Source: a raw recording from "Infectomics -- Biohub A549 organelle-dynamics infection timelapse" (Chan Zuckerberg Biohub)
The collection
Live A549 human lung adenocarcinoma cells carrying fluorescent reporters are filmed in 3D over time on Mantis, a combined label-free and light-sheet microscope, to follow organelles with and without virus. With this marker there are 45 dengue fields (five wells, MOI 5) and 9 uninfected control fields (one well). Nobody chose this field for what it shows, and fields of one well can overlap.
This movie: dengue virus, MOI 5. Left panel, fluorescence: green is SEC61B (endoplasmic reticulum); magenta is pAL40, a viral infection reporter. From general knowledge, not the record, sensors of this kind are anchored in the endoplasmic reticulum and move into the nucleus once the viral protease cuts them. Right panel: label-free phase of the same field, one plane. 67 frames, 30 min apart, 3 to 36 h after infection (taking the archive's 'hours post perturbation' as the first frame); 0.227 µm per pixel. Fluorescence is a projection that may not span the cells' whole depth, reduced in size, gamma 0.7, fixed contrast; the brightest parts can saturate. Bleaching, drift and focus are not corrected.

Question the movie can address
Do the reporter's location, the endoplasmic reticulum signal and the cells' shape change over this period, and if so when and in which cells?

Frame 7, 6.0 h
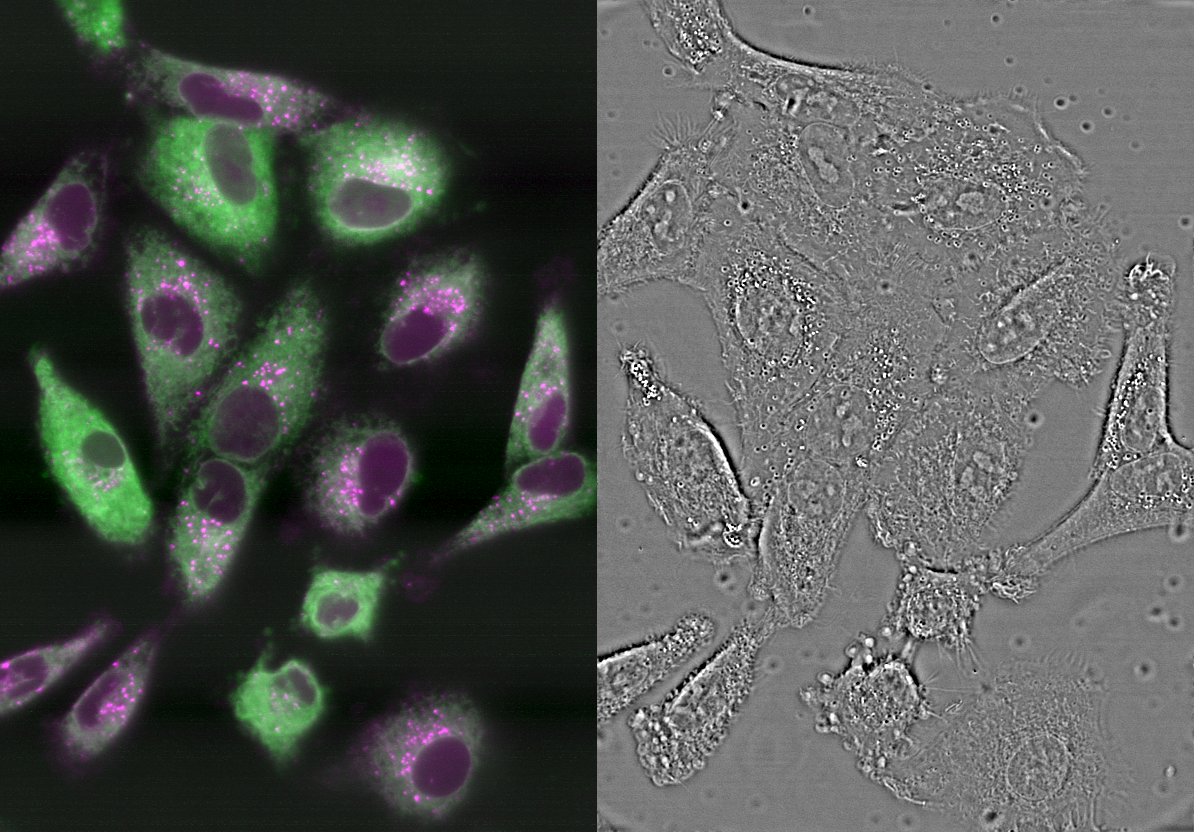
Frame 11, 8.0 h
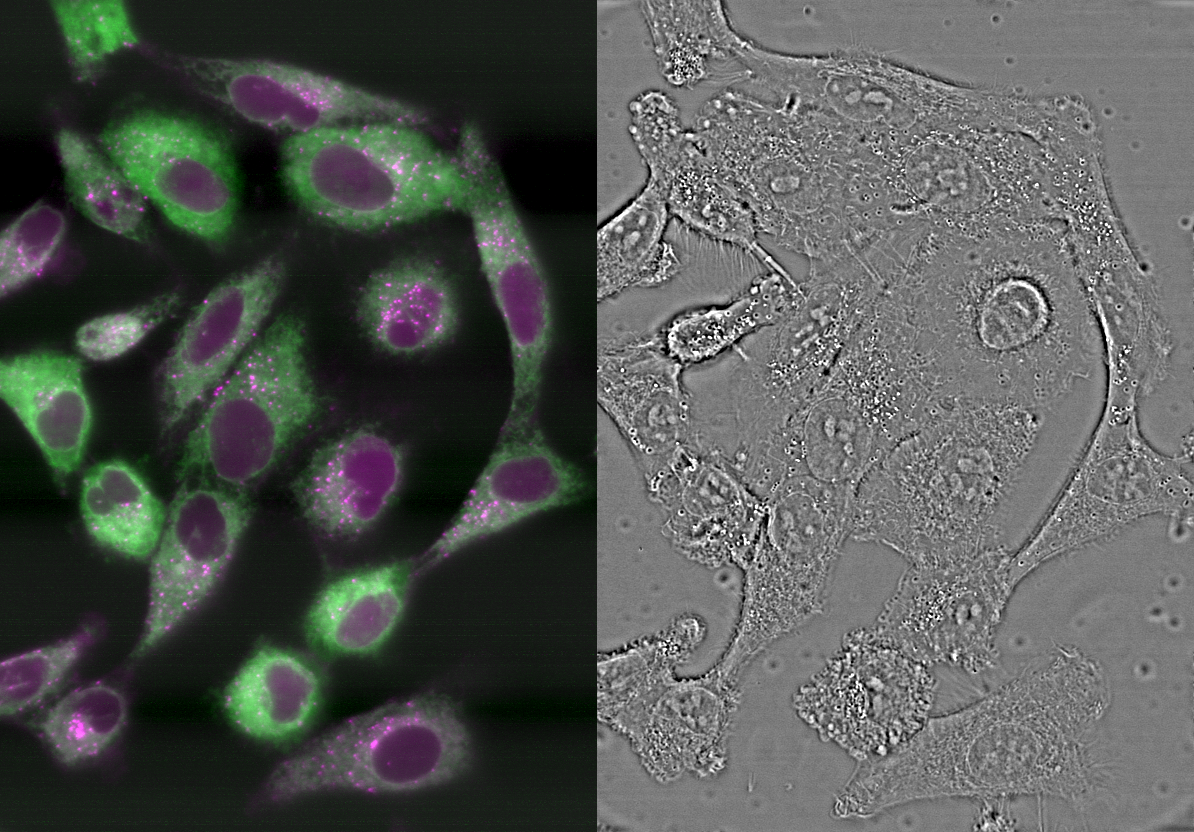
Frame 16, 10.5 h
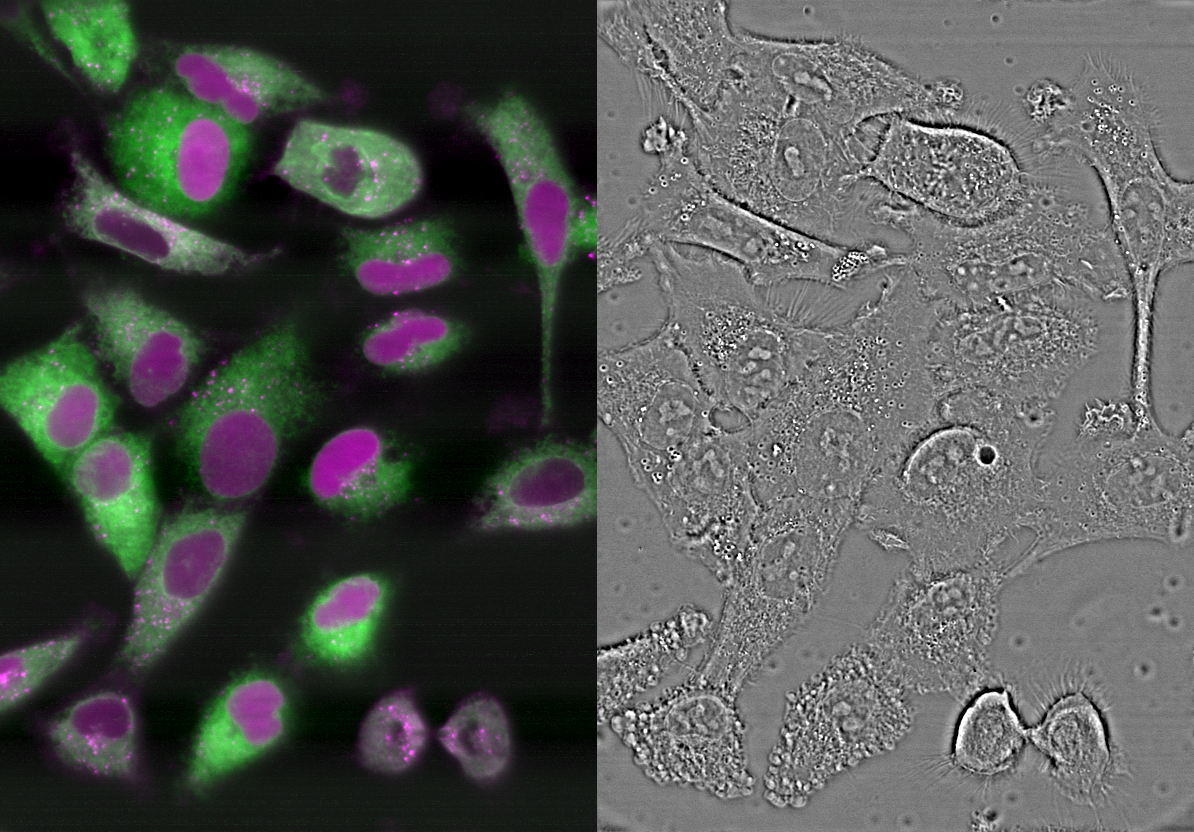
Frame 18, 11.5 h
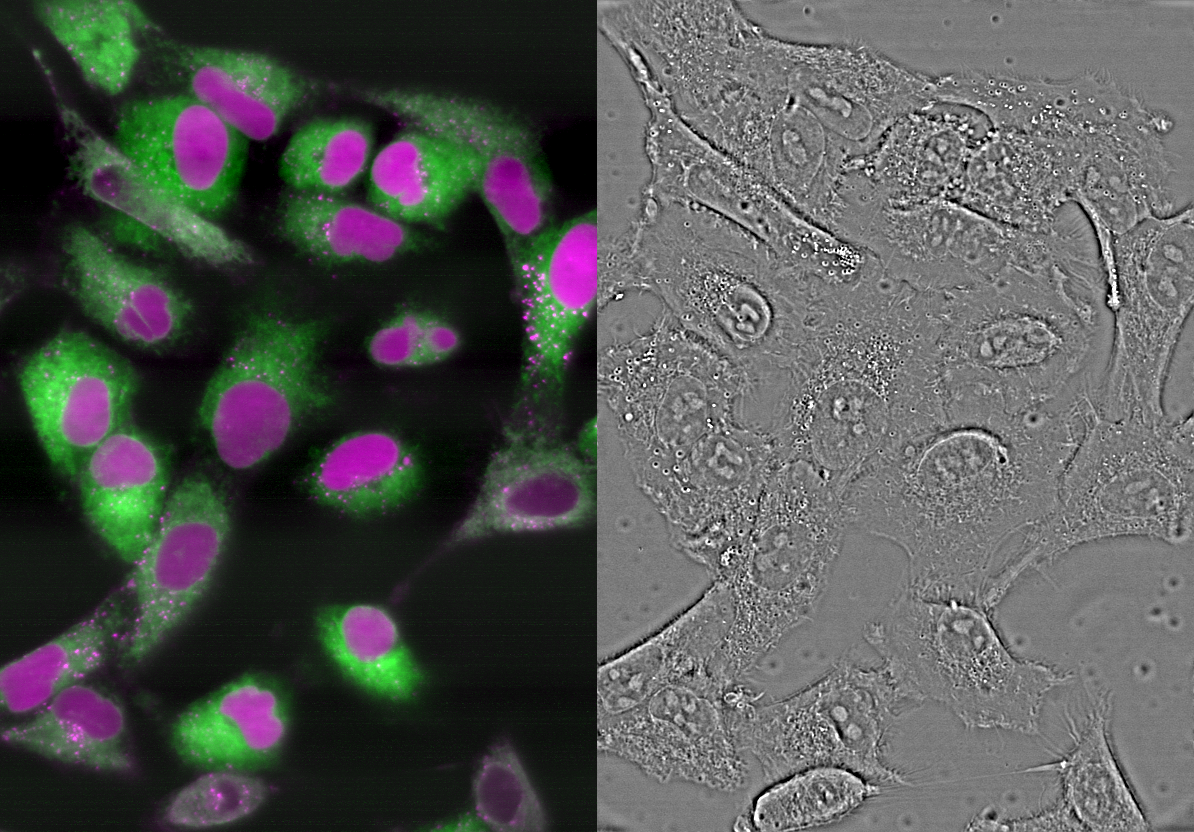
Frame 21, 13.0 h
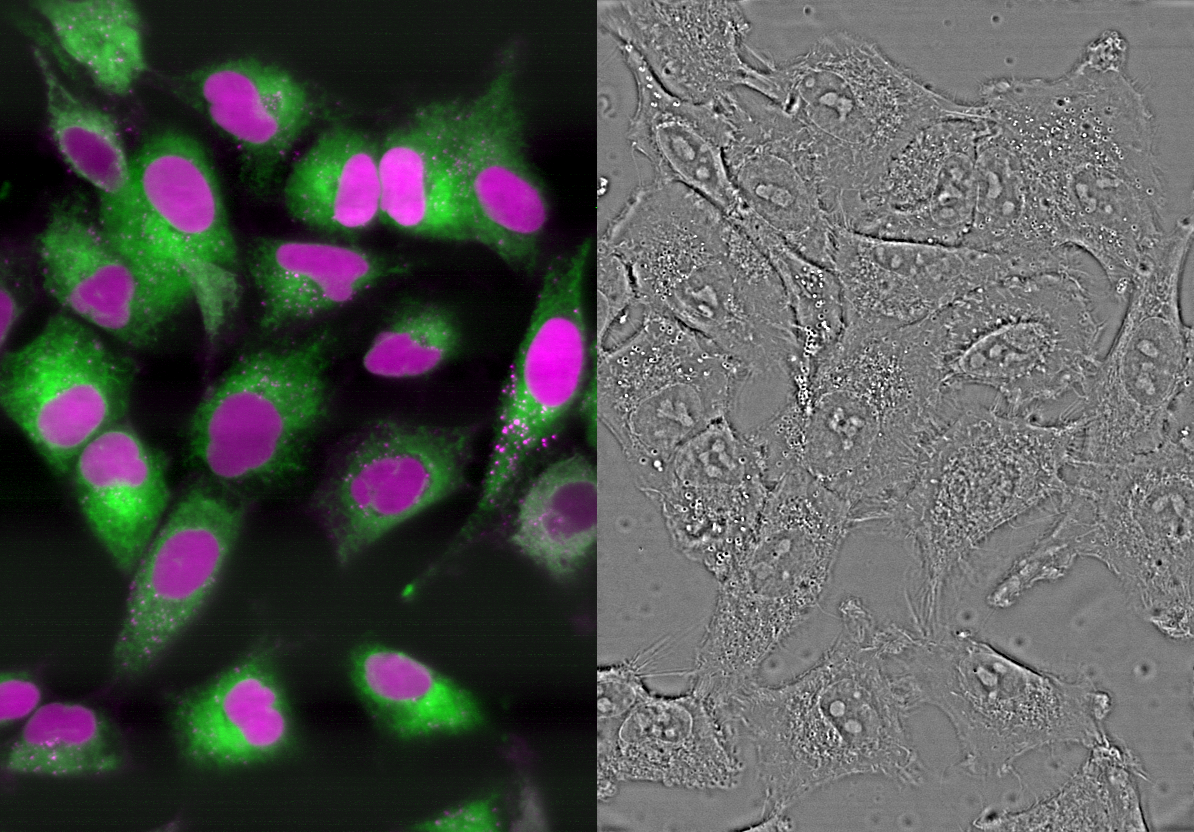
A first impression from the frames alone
Sister cells tend to share the same fate, dying or surviving together, even though sisters die hours apart. Seen, from the notes and contact sheets: both daughters die in three pairs (upper-left at 22.0 and 30.0 h; upper at 23.0 and 28.5 h; right-of-centre at 33.0 and 35.0 h). Both branches appear alive at 36 h in three others (left, lower and domed upper-middle). Only the central pair is split, with one daughter lost at 21.5 h. Six of seven traceable pairs agree. With seven deaths among fourteen daughters, random pairing would give agreement this strong about 8% of the time (my calculation), so this is only a lead. Inference: something inherited at division, such as viral load, replication compartments, stress or apoptosis-protein levels, biases whether a cell dies, while the moment of death is looser.

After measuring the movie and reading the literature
Sister cells often share death or survival
In five dengue-infected wells, 33 of 40 pairs of daughter cells shared the same fate, dying or surviving together, more often than shuffled cells would, but how late after infection each pair was born may explain much of this.

Many cells in these fields divided in the first 20 hours of dengue infection, so sister fates can be compared. I followed each lineage in the main movie through all 67 frames and rechecked crossings and most deaths. The first reader's seven pairs are correct: three in which both daughters die, three in which both survive, one split. One surviving pair was missed. Seven of eight pairs agree, against 3.8 by random pairing (p = 0.049).

In five infected wells together, 33 of 40 pairs agree against 26.7 by shuffling within fields (19 deaths, p = 0.008). B2, B3 and A4 carry the excess. B4 goes the other way (4 of 7), A3 has one death, and without B2 p is 0.10. I saw no deaths in the one uninfected movie.

The result that most limits the claim is birth time. Within fields, lineages that divided later died more (p = 0.004). In B2 none of the eight daughters born by 9.5 hours died, and seven of eight born from 11 hours did. Sisters share a birth time by definition. A model with field and division time expects 30.35 agreeing pairs, so 33 is no longer surprising (p = 0.20); a 10-hour cut gives p = 0.14, other cuts 0.01 to 0.14. B3 shows no birth-time trend, so this is not shown to be the whole story.

Proximity does not explain it. Sisters and nearest non-sisters were equally far apart (26 and 27 um), yet when a cell died its sister also died in 12 of 19 cases and its nearest tracked non-sister in 3 of 19. For non-sisters born at the nearest time the figure was 6.0 of 19. Sisters resembled each other in reporter and SEC61B brightness, but neither consistently marked dying cells.

The claim that the hour of death is looser fits: sisters died 1 to 8 hours apart, with the same 5.25-hour median gap as unrelated deaths, in only six pairs.

The observation is real but modest, and applies to the pairs I could trace in five fields. Inheritance at division is untested: no viral or apoptotic factor was measured, and it is not separated from birth time. Display and projection are unlikely to have produced the result, since dead cells leave debris; unblinded tracing and dropped pairs remain weaknesses. Sister concordance in death is established for drug-treated cells (PMC6299096; PMC6303304). I found no report for virus-infected sisters. Blinded tracking of all 45 infected fields with division time as a covariate would decide it.

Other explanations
1. Birth time after infection, which sisters share by definition. For: p = 0.004 within fields; complete separation in B2; p = 0.03 in B4; adjusted excess not significant. Against: no trend in B3 (p = 0.54), no clear trend in A4 or A3; birth-time-matched non-sisters share death less than sisters (6.0 against 12 of 19, untested for significance). About 45% as the main explanation.
2. Small-sample chance. For: no field outside B2 is below p = 0.05, and the four others together give p = 0.10. Against: pooled p = 0.008. About 20%.
3. Local clustering of death. Against: nearest non-sisters 3 of 19, sisters 12 of 19. About 5%.
4. Lineage reporter or SEC61B level. For: sisters resemble each other in nuclear reporter (p = 0.001) and perinuclear SEC61B (p = 0.005). Against: neither separates dying from surviving cells in B2, B3 or B4 (p = 0.29 to 0.95); A4's reporter p = 0.03 rests on two dead cells. About 5%.
5. Censoring at 36 h. Three split pairs have a first death at 33.5, 34.5 (B3) and 34.0 h (A3), too late to see a sister following up to 8 h later. This works against concordance.
6. Tracking error. Crossings rechecked at higher zoom; no second observer.

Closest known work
Nearest: PMC6299096 (passages opened): colon cancer cells with cisplatin; sister fates similar whether division came before or after drug, death times correlated (rho about 0.64, 93 sister pairs), not explained by proximity. Same: sister concordance and the distance-matched control. Different: drug not virus; sisters there also die at correlated times, not seen here in six pairs.
PMC6303304 (passages opened): leukaemia cells with vincristine; sister times-to-death correlated and dependent on cell-cycle progress. Same: sister correlation with a timing effect. Different: drug, non-adherent cells.
PMC5850402 (passages opened): A549 cells with an ER-anchored Zika cleavage reporter; over 50% of cells die within 16 h of nuclear translocation, mostly infected cells. Different: Zika; no sister analysis in the passages returned.
PMC6146703 (abstract only): adenovirus genomes passed equally to daughters at mitosis; not about death.
PMC5785974 (abstract only): mitochondrial content sets apoptotic fate in HeLa cells; no virus.
Searches for sister fate under virus infection returned no match; they cover open titles and abstracts only.
Left as new: the same kind of concordance in dengue-infected cells, and its overlap with birth time.

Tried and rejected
- Proximity: rejected by the distance-matched test.
- Nuclear reporter or SEC61B brightness at 20.5 h as predictor: no consistent difference.
- Sister synchrony of death: not found, six pairs.
- Birth-time-adjusted tests: run; mostly not significant, which lowered my probability for inheritance.
- The 10 h cut was chosen after seeing the data, so other cuts, rank halves (p = 0.16) and continuous time were run too.
- Left out: pairs leaving the frame or ambiguous (in all five wells), and divisions after about 20 h. One of these, a reporter-negative B4 pair (21 h), appeared to lose both daughters at about 28 and 30.5 h.
- Three reporter-negative A3 pairs count among the 40 but not in the spatial and brightness tests (37 pairs, 74 cells).
- Not possible here: blinded second tracing, viral RNA measurement, all 45 fields.

